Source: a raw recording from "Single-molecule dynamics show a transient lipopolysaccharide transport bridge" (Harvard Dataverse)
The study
The authors image single dye-labelled subunits (LptA, B, C, D or E) of the machine that carries lipopolysaccharide (LPS) from the inner to the outer membrane of bacteria, inferred to be live Escherichia coli. Fast recordings (0.1 s per frame) serve tracking; slower ones (0.5-1.3 s) serve spot lifetimes. Other recordings use induced LptC variants or LpxC inhibition.

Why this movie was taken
It is one of many lifetime recordings, here of untreated cells with no stimulus. Grey is labelled LptB, the cytoplasmic ATPase of the inner-membrane complex; tag and exact dye are unknown. TIRF lights only the cell side next to the coverslip; cell outlines are not shown. Single panel: 150 consecutive frames, 0.50 s apart, 0 to 74.8 s, the start of a 200 s recording. The field is a spot-rich 30.7 µm crop, enlarged 2x to 0.080 µm per pixel, lightly smoothed, with static background subtracted and fixed contrast; the brightest objects saturate. Bleaching and drift are uncorrected. Spots are diffraction-limited, can vanish by bleaching, blinking or leaving the lit zone, and may include dye stuck to the glass. Brightness and counts cannot be compared between movies.

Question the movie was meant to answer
How long do individual LptB spots stay visible, and do they move or stay in place while they last?

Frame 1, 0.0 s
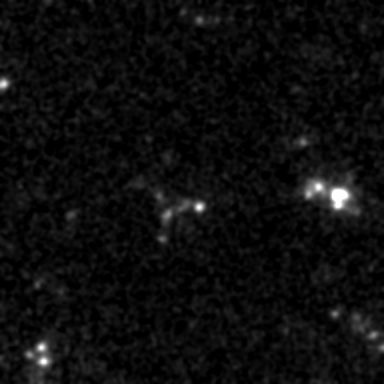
In this system, LptB burns ATP to lift lipopolysaccharide out of the inner membrane of the bacterium, inferred to be E. coli. From other work, two LptB subunits sit on the cytoplasmic face of the LptF-LptG transporter. With LptC, they push LPS onto a periplasmic bridge of LptA, which leads to LptD-LptE in the outer membrane. LptB should therefore report the bridge's mobility from its inner end. A complex not joined to a bridge should diffuse in the fluid inner membrane, whereas one linked to nearly immobile LptD should stay put, and LptB free in the cytoplasm would move too fast to form a sharp spot. Without any stimulus, the recording asks how long each spot lasts and whether it stays in place.

At the start, labelled LptB is sparse and patchy. Compact spots gather in groups a few micrometres across or less, probably each in one or a few cells: a tight trio, a branched string ending in a sharp spot, and a saturated cluster likely holding several dyes. The sharp spots fit LptB held nearly still during the exposure, probably in membrane complexes, though dye stuck to glass would look alike. Fainter, hazier patches may be moving or out-of-focus molecules. One frame cannot show residence or motion.

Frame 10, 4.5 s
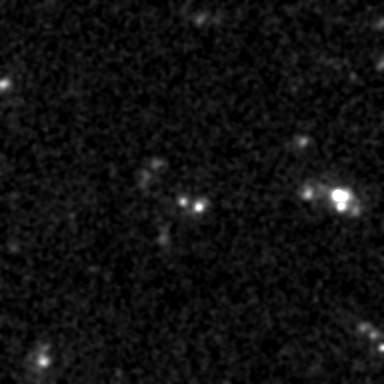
LptB is already showing two behaviours: some molecules stay put for seconds, while others come and go within a second or so. In the central group, the sharp spot holds its position throughout, as expected if LptB is anchored through a bridge to the outer membrane. Beside it, the hazy string gives way by 1.0 s to a second compact spot. This looks like mobile LptB becoming confined, perhaps on joining a bridge, though a new molecule or dye recovery is possible. That spot is brightest at 1.5 s, then abruptly dims by 2.0 s without leaving its place, probably because one of several dyes bleached or departed.

The trio's upper spot disappears between 1.5 and 2.0 s while its lower neighbour remains, and the saturated cluster stays put. Next to that cluster, one sharp spot loses its definition by 1.0 s, leaving shifting haze that fits release into the fluid membrane. Adsorbed dye could mimic the lasting spots, and bleaching or blinking the losses.

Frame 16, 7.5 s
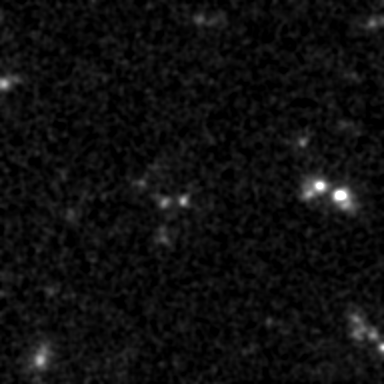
LptB keeps exchanging between held and unheld states, and one of the arrivals is at a place already used. Beside the saturated cluster, a compact spot appears by 5.0 s within about 0.1 µm of the one lost at about 1 s, stays there and grows stronger through 7.5 s. A fixed docking point that catches roaming LptB again would do this, perhaps as its bridge re-forms, though a blinking dye would look the same. One anchored dye should not brighten like this, so tighter confinement, a second labelled LptB within the resolution limit, or movement closer to the coverslip would each fit.

In the central pair, the brighter spot is gone within one frame after 4.5 s and its neighbour remains in place. An abrupt loss with no visible drift fits bleaching as well as release. Another spot appears on the neighbour's far side at 6.0 s, weakens, then strengthens again at 7.5 s, so blinking or repeated brief confinement could shorten apparent lifetimes. The patchy group at the lower right keeps rearranging beside a fixed spot, consistent with mobile LptB sharing the membrane with held LptB.

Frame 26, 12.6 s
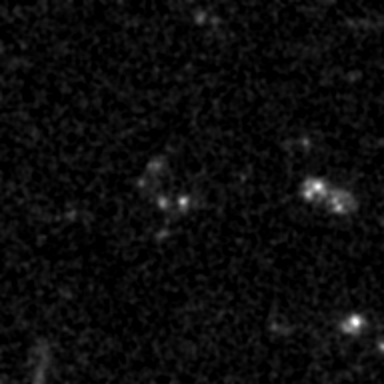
LptB is now seen passing both ways between mobile and held states. In the lower-right group, the shifting haze gives way by 8.5 s to a sharp, bright spot that keeps its place through 12.6 s. This is what capture of a diffusing complex by a bridge should look like, although a new arrival fits too. Of two weaker spots beside it, one has held its place since the start and the other since about 8 s; both fade at about 11 s.

The brighter spot of the saturated pair does the reverse. It loses almost half its light by 9.5 s without spreading, as when dyes bleach or leave, then splits by 10.0 s, shifts to one side by 11.0 s and ends as a grainy patch roughly 2 µm across that keeps most of the remaining light. That second part argues for LptB released into the membrane. Its neighbour remains throughout. The lower-left spot, held since the start, also turns into an elongated haze at 8.0 s, as release would produce.

In the central pair, one site flares at 8.5 s and settles while the other nearly fades, then recovers by 11.5 s, so blinking or rebinding still complicates lifetimes. The left-edge spot is gone by 8.5 s, leaving no trace, so bleaching is equally likely there.

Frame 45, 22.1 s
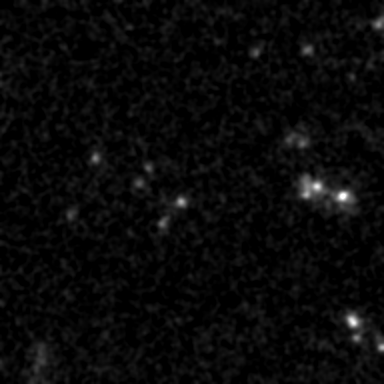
LptB released earlier now seems to be recaptured. Beside the persistent cluster, the grainy patch briefly shows a spot at 14.1 s, is haze again at 15.6-17.1 s, then resolves from 17.6 s into a compact spot that stays put through 22.1 s. This strengthens the idea that the haze is mobile LptB and that a complex there has become anchored, probably by joining a bridge, though a newly arriving molecule or dye recovery remains possible.

Not every confinement lasts: in the elongated haze at the lower left, probably LptB roaming one cell's membrane, a sharp spot seen at 16.6-17.6 s is absent at 15.6 and 19.1 s, when only haze remains.

Other LptB is held far longer. The main lower-right spot has kept its place since 8.5 s. Beside it, a weaker spot returns by 14.6 s within about 0.2 µm of the one lost at 11 s and lasts through 22.1 s, so one site may catch LptB twice, or a dye may have blinked. Two isolated spots, first clear at 15.1 and 15.6 s, persist to the end of the interval. In the central pair, one site is dark by 14.1 s, while the other lasts but dims, so bleaching could still set some of these lifetimes.

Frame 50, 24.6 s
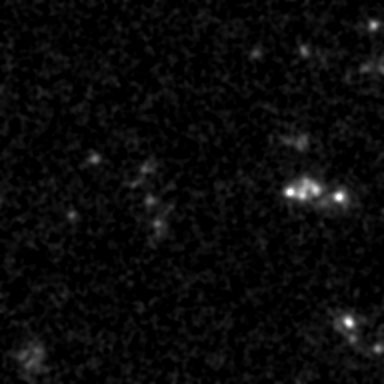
The cells now slide together over the coverslip, by about 0.3 µm here, which separates LptB held inside cells from dye held on the glass. The main lower-right LptB and the cluster spot that resolved at 17.6 s travel with the other cell groups, so both seem anchored in their cells; the cluster spot is still sharp after about 7 s. Two isolated spots do not move with the cells, as expected of dye stuck to the glass.

A new compact spot appears beyond the cluster's far end at 23.6 s and is at full strength by 24.1 s. It hardly moves while the cell slides, so adsorbed dye is at least as likely as capture by a bridge. The brighter LptB at that end, held there since 5.0 s, dissolves by 23.6 s into a shifting, grainy mass, which suggests release into the membrane after about 18 s.

The central group's brighter spot weakens at 23.1 s and is gone by 23.6 s, after about 22 s, so departure or bleaching fits. The main lower-right LptB dims for one frame at 24.1 s, then is sharp again in the same cell position. Its hold, now about 16 s, may include brief loosening or blinking, which a strict lifetime count would split. The lower-left haze spreads without resolving, consistent with LptB still unanchored.

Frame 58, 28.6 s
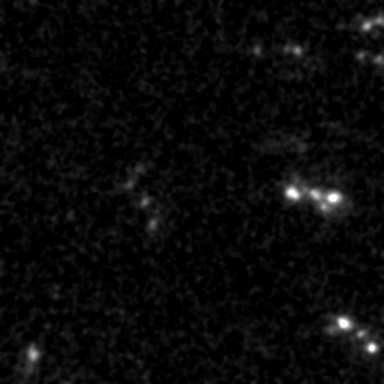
LptB keeps switching between roaming and being held, and the holds last very different times. Just above the saturated cluster, haze condenses into a spot at 25.6 s that weakens by 27.1 s, is compact again at 27.6 s and is spread thinly by 28.6 s. Two seconds or so of confinement fits a complex that stalled without lasting anchorage. In the lower-left cell, spots at 25.1 and 26.1 s lie about 1.3 µm apart, haze returns, then a compact spot at 27.6-28.1 s weakens in place. This LptB is still mobile and only fleetingly confined.

By contrast, the main lower-right LptB has now lasted about 20 s, and a second spot beside it persists from 26.1 s, perhaps a newly anchored complex. The cells slide by another 0.45 µm or so, and LptB in the lower-right, central and upper groups and at the cluster's right end travels with them at steady spacing. Those molecules are therefore held by the cell and not by the glass. The spot at the cluster's left end stays where it appeared at 23.6 s while the cell moves past it and another spot joins it, so it is probably adsorbed dye overlapped by cellular LptB. An isolated spot that had likewise not moved with the cells vanishes by 25.6 s without haze, as bleaching of stuck dye would produce.

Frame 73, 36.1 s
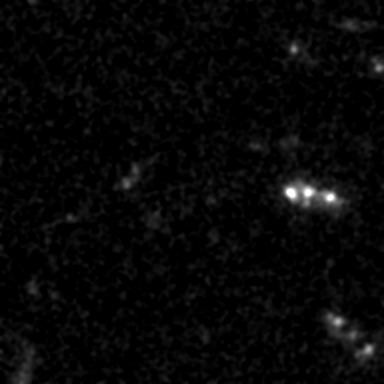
The main lower-right LptB stays anchored while probably losing part of its dye. It is sharp and steady until 32.1 s, then falls within about a second to a little over half its brightness, and remains at the same site through 36.1 s despite brief flares and faint partners beside it. A single step with no movement away fits bleaching of one of two dyes better than release, and since each complex carries two LptB subunits (PMC9972910), one molecule could show this. Two neighbouring complexes, or the loss of one, would look alike. The lowest spot also keeps its place; a partner appears beside it at 34.1-35.1 s and fades. The cells slide a further 0.3 µm, more slowly, and both of these sites go with them.

In the saturated cluster, the right spot has now held for about 18 s and the left one persists, while LptB between them keeps rearranging until a sharp spot appears at 35.6-36.1 s. This is probably a roaming complex just captured, but two frames cannot show that the hold lasts.

Elsewhere, holds are shorter: a central-group spot sharpens by 31.6 s and is only haze by 33.6 s, and the lower-left LptB is compact at 31.1-33.1 s, then diffuse again. LptB may therefore be held for widely different times.

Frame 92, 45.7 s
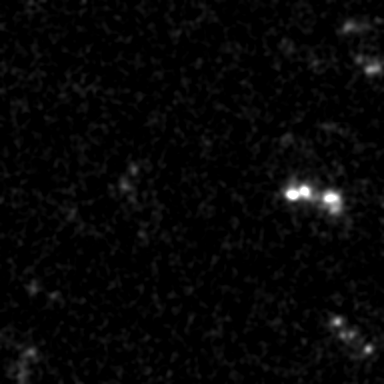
Held LptB persists in the lower-right group while mobile LptB is caught repeatedly nearby. The main spot keeps its place at its reduced brightness, a hold now of about 37 s, as a close companion is lost after 37.7 s. Two weaker spots beside it hold position from 39.2 s, and another stands next to the lowest spot from 40.7 to about 44.7 s, within about 0.2 µm of where one showed briefly at 34.6 s. Several anchor points seem to lie along this group.

The capture between the cluster's outer spots was brief. That spot is gone by 36.6 s, and LptB there is mobile until a spot settles by 43.7 s and lasts through 45.7 s. Allowing for the cells' slow sliding, it lies within about 0.2 µm of the earlier one. A roaming complex probably returned to the same anchor point, though dye recovery would look alike.

In the lower-left cell, LptB is compact at 37.1-38.7 s and again at 43.7-44.7 s at sites about 0.3 µm apart, with haze between, so one anchor point may catch LptB repeatedly, although blinking is possible. The isolated upper spot, which had travelled with the cells, now moves about 0.5 µm relative to them between 36.1 and 38.7 s, alternately sharp and blurred, and fades to haze by 39.7 s. Slow loosening and release fit better than bleaching alone.

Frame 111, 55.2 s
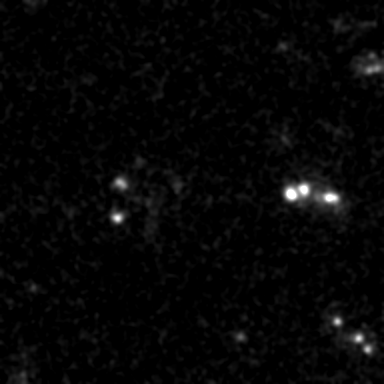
LptB gains new holds in the central group. The upper spot sharpens from haze by 47.2 s and stays put until 51.2 s; from 51.7 s the compact spot lies about 0.4 µm to one side and then brightens. One complex may have passed between nearby anchor points, or one molecule may have replaced another. A second spot appears below it at 50.2 s, in a single step with no haze at that site before, and stays fixed and bright through 55.2 s, so a fresh arrival, dye recovery or adsorption fits there at least as well as capture. Between them, a third spot is compact at 50.2 and 51.7 s and gone by 52.2 s.

The newer capture in the cluster is longer than its predecessor: it has now kept its place for about 11 s, dimming around 52 s and then recovering. In the lower-right group, the two outer spots stay put, the main one now held for about 47 s, while the weaker LptB between them rearranges until a sharp spot sits beside the lowest from 54.7 s.

In the lower-left cell, LptB is compact near its earlier site again at 52.2 s, then about 2.4 µm away at 53.7-54.2 s. The first supports repeated catching, or blinking, at one anchor; the second suggests that the cell has more than one.

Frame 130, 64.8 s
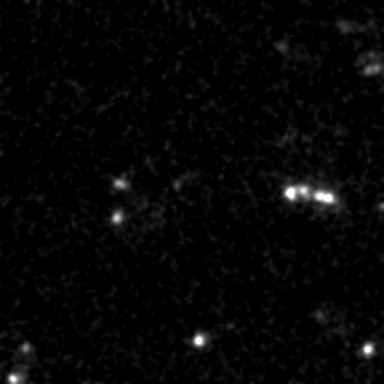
LptB in the lower-left cell, until now caught only fleetingly, appears to have gained a longer hold. A compact spot forms at the cell's lower end by 58.2 s, within about 0.1 µm of where one showed for about half a second at 53.7-54.2 s, and keeps that place through 64.8 s, while LptB higher in the cell sharpens only intermittently. A roaming complex probably joined a bridge there, though successive molecules could share the site.

The main lower-right LptB goes the other way: held at one cell position for about 56 s, it drops at 64.3 s and by 64.8 s its site is dark and only faint haze remains, centred over 1 µm away. That suggests release, although bleaching could have exposed another mobile molecule. The lowest spot stays fixed.

Both central holds last, now about 13-15 s at their present sites, and the cluster's newer capture reaches about 21 s, though dimmer. The cluster's right spot, held for some 46 s, resolves into two from 63.8 s, perhaps a second complex captured beside it. A bright isolated spot switches on at 63.8 s without preceding haze, so arrival, dye recovery or adsorption all fit.

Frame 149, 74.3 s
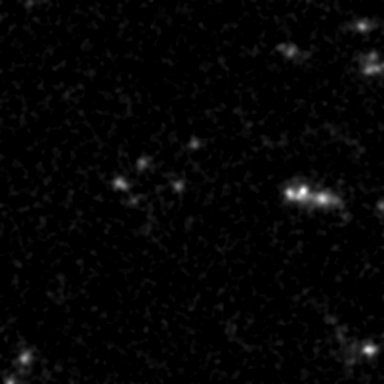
LptB in the cluster's right half loses its hold in steps. The right spot of the pair, at one cell position since 17.6 s, goes at 70.3-70.8 s after about 53 s, with roughly 40% of the local light lost and only faint haze left, so bleaching or departure fits. The left spot stays sharp until 72.3 s and by 72.8 s has dissolved into haze about 2 µm long that keeps most of the remaining light, which fits release into the membrane. By 73.8 s a spot condenses close to this last site, perhaps a fresh capture. The newer capture beside the cluster's left spot has meanwhile lasted about 30 s, though its brightness fluctuates.

In the central group, the lower spot dims at 71.3 s and is gone by 71.8 s without haze, after about 21 s; having also switched on in one step, it may be a single dye that bleached or left the glass. The upper one remains. Of two weaker spots beyond it, one is new from about 67.8 s and the other has flickered at its site since about 46.7 s, so both could be anchored complexes.

The lower-left hold weakens from 70.8 s, after roughly 12-13 s, as LptB higher in that cell sharpens. The bright isolated spot fades at 67.8 s and vanishes by 68.3 s without haze, about 4.5 s after it appeared, so bleaching or detachment from the glass fits as well as unbinding.

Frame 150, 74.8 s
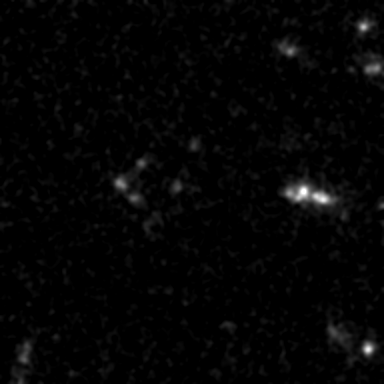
Over this single half-second step, most held LptB stays in place while mobile LptB keeps rearranging. The lowest lower-right complex is still sharp at its site as the faint haze beside it changes shape, consistent with an anchored molecule next to a roaming one. In the cluster's right half, the spot that condensed at 73.8 s is still there and now has a close partner on its left, which slightly supports recapture. One more frame cannot show a lasting hold.

In the lower-left cell, LptB that was compact a frame ago is stretched into weak haze, as expected if it was only briefly confined. A faint central spot strengthens just below the upper held one, so capture, blinking or a new arrival all fit. The cluster's left spot dims in place to its lowest level since it reached full strength at 24.1 s, so part of its dye may have bleached or left.

Across the recording so far, LptB stays visible at one site for anything from half a second to more than 50 s, and the lowest lower-right site has been occupied for the whole 75 s, perhaps by successive molecules. Bleaching, blinking and overlapping molecules mean these times are not bridge lifetimes.

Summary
LptB burns ATP on the cytoplasmic side of the inner membrane, driving LPS onto an LptA bridge to the outer membrane. From other work, inner-membrane proteins generally diffuse freely, outer-membrane proteins barely move, and a bridge between them can pass on that restriction (shown for TolA, PMC5852019). LptB should likewise diffuse when unbridged and stop when tied to LptD.

Throughout the movie, LptB appeared both as shifting haze, probably mobile complexes, and as fixed spots, probably held ones. Spots formed from haze at 8.5 s in the lower-right group, 17.6 s in the saturated cluster and 47.2 s in the central group. Others dissolved into haze at 8.0 s in the lower-left cell, and in the cluster at 10-12.6 s and 72.8 s, as release would produce, although part of the light was often lost first without spreading. Between about 19 and 40 s the cells slid together by about 1.4 µm over the coverslip. Long-held spots travelled with them while a few isolated spots stayed still, so most of the held LptB followed through that slide was anchored in cells and not stuck to glass. LptB therefore seems to cycle between the two states without any stimulus, although no bridge was seen directly.

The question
Partly answered. LptB spots lasted from one or two frames to about 53 s (cluster's right end, 17.6-70.3 s) and 56 s (main lower-right spot, 8.0-64.3 s). The lowest lower-right site was occupied for the whole 74.8 s, perhaps by successive molecules, and spots still present at the end give only minimum times. Relative to their cells, sharp spots mostly stayed within about 0.2 µm. Exceptions include an upper spot that moved about 0.5 µm before it faded (36.1-38.7 s) and a central one that jumped about 0.4 µm (51.7 s). Other motion appeared as haze before or after a hold. The spot at the cluster's left end from 23.6 s did not travel with its cell and is probably adsorbed dye, at least in part; spots that appeared after the sliding stopped cannot be tested this way. Bleaching, blinking and overlapping molecules prevent reading these times as bridge lifetimes; that needs drift-corrected tracking of many spots and a bleaching control.

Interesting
1. Compact LptB returned to places it had left, within about 0.1-0.2 µm once sliding is allowed for: beside the cluster at about 0 and 5.0 s, between its outer spots at 36.1 and 43.7 s, and at the lower-left cell's end at 54 and 58.2 s. One LptD may be a lasting dock that catches complexes repeatedly. Confidence is low to moderate, because blinking looks alike. Two-colour imaging with LptD, beside a fixed-cell blinking control, would test it.

2. The main lower-right LptB fell to a little over half its brightness at about 32-33 s, stayed in place, and only vanished at 64.8 s. One complex carries two LptB subunits (PMC9972910), so this could be two dyes lost one after the other, or one LptB leaving a complex that stays anchored. Confidence is low, because two neighbouring complexes would look alike. Counting bleaching steps in fixed cells, and a differently coloured dye on LptF or LptG, would separate these.

3. Groups differed: lower-left LptB was mostly diffuse after 8 s, with only one hold of about 12 s, while the cluster kept spots almost throughout. Cells may differ in how many bridges they hold, perhaps with growth or LPS supply. Confidence is low, since groups are not proven cells, dye number differs and one cluster spot may be on the glass. Cell outlines, a growth marker and per-cell bound fractions would test it.

